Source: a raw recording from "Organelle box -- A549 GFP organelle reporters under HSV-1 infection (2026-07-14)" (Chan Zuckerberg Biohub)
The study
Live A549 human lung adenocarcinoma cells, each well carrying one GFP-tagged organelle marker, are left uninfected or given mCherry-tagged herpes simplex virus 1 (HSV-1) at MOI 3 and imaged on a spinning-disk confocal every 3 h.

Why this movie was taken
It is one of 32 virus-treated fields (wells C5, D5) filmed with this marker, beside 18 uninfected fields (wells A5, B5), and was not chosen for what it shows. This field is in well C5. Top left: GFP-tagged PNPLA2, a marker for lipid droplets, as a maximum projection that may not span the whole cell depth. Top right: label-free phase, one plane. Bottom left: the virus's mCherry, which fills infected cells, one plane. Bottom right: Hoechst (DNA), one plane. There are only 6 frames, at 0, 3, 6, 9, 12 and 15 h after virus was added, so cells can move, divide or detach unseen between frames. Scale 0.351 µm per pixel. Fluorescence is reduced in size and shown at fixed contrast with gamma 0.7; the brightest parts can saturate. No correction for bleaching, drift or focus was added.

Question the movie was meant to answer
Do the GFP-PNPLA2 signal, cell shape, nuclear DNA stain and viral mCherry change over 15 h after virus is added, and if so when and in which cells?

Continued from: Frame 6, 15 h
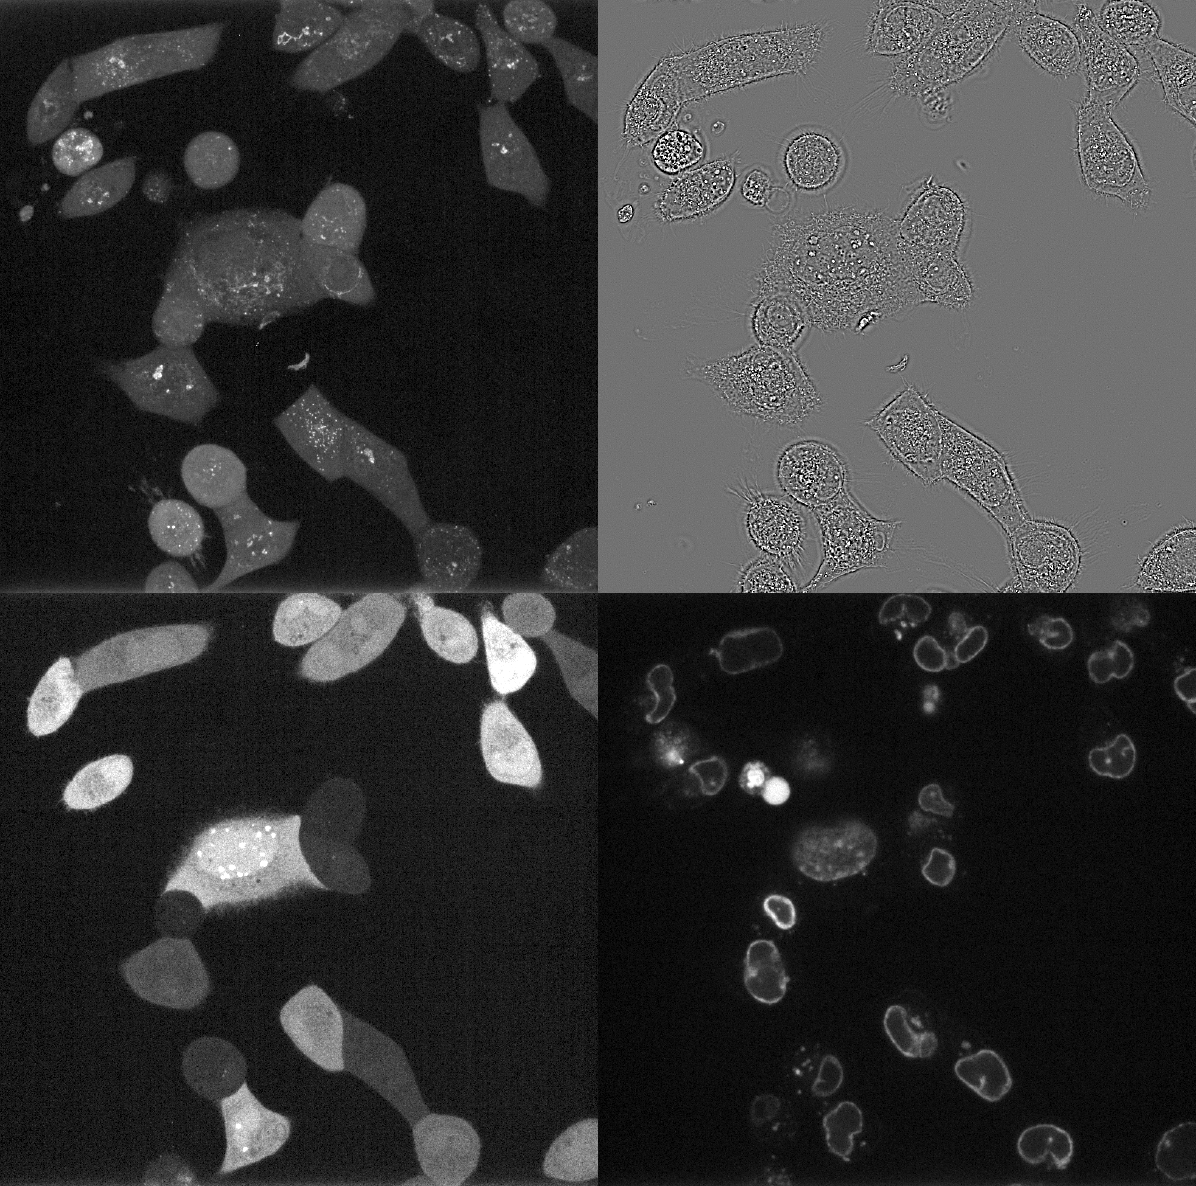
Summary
HSV-1 takes over the nucleus to express its genes and copy its genome, and the A549 cells around that nucleus change shape. At 0 h the cells are mostly spread, with GFP-PNPLA2 lipase on scattered puncta, probably lipid droplets, over a diffuse pool. By 3 h several have contracted and a few appear to be dying, all without detectable mCherry. Viral expression becomes visible in about four cells at 6 h and a dozen at 9 h, and reaches most living cells by 15 h. This staggering probably reflects differing virus dose, entry time or cell state (onset varies by more than 3 h between cells in other work, PMC5671993), though spread from early infected cells could contribute to the latest starters. As expression proceeds, most nuclei change from textured ovals to hollow DNA rims, consistent with replication compartments pushing host chromatin outward. Most infected cells remain attached at 15 h. Lipase puncta persist well into infection; at 12–15 h some positive cells gather them into coarse clumps.

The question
The movie answers this largely for virus, DNA and shape, and only partly for lipase. Viral mCherry clearly rises from 6 h in most cells, at different times. DNA hollowing begins at 6 h, is widespread by 12–15 h (about three quarters of measurable nuclei), and accompanies or precedes detectable mCherry; three uninfected fields keep mostly filled nuclei. Cell shape changes from 3 h: the area covered by cells falls from about 53% to 32%, and falls in two other infected fields, while it rises in the uninfected ones, partly perhaps by growth. Contraction therefore goes with virus exposure, although it precedes the reporter and some positive cells re-spread. GFP-PNPLA2 changes unevenly: the tapered cell and the middle cell of the lower-right chain form clumps at 12–15 h, while that chain's upper cell keeps scattered puncta. Puncta per cell area fall by about 40% by 15 h, but uninfected fields lose as much, so that loss is not evidence of a viral effect and may include bleaching. Whether clumping is viral remains open.

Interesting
1. The central cell's nucleus enlarges about 1.6-fold in cross-section from 0 to 12 h, keeps patchy DNA and gains mCherry foci at 9–15 h, instead of forming a rim. The foci lie on dense bodies visible in phase and on brighter Hoechst spots. The angular cell has foci with a DNA rim, so foci and patchy chromatin are separable. They could be replication or capsid assembly sites, or tagged-protein aggregates, as seen with some tags on the capsid protein VP26 (PMC3432071); this virus's tag is not stated. Staining for ICP8 and capsid protein would test it.

2. Compact cells beside the central cell contract by 9 h, two begin to lose central DNA by 12 h, and all show only weak mCherry at 15 h. Contraction may mark slow early infection, or already stressed cells may support expression poorly. I am moderately sure of the order. Frequent imaging with ICP4 staining, and mock-treated cells, would separate these.

3. One of these cells, right of centre, goes from nearly smooth GFP-PNPLA2 at 9 h to a bright mesh at 12 h and a ring matching its DNA rim at 15 h. The lipase may have moved onto endoplasmic reticulum and then the nuclear envelope. But this is one cell, projected cytoplasm could mimic a ring, and uninfected cells also show perinuclear lipase. Z-stacks with lamin, ER and neutral-lipid stains would test it.

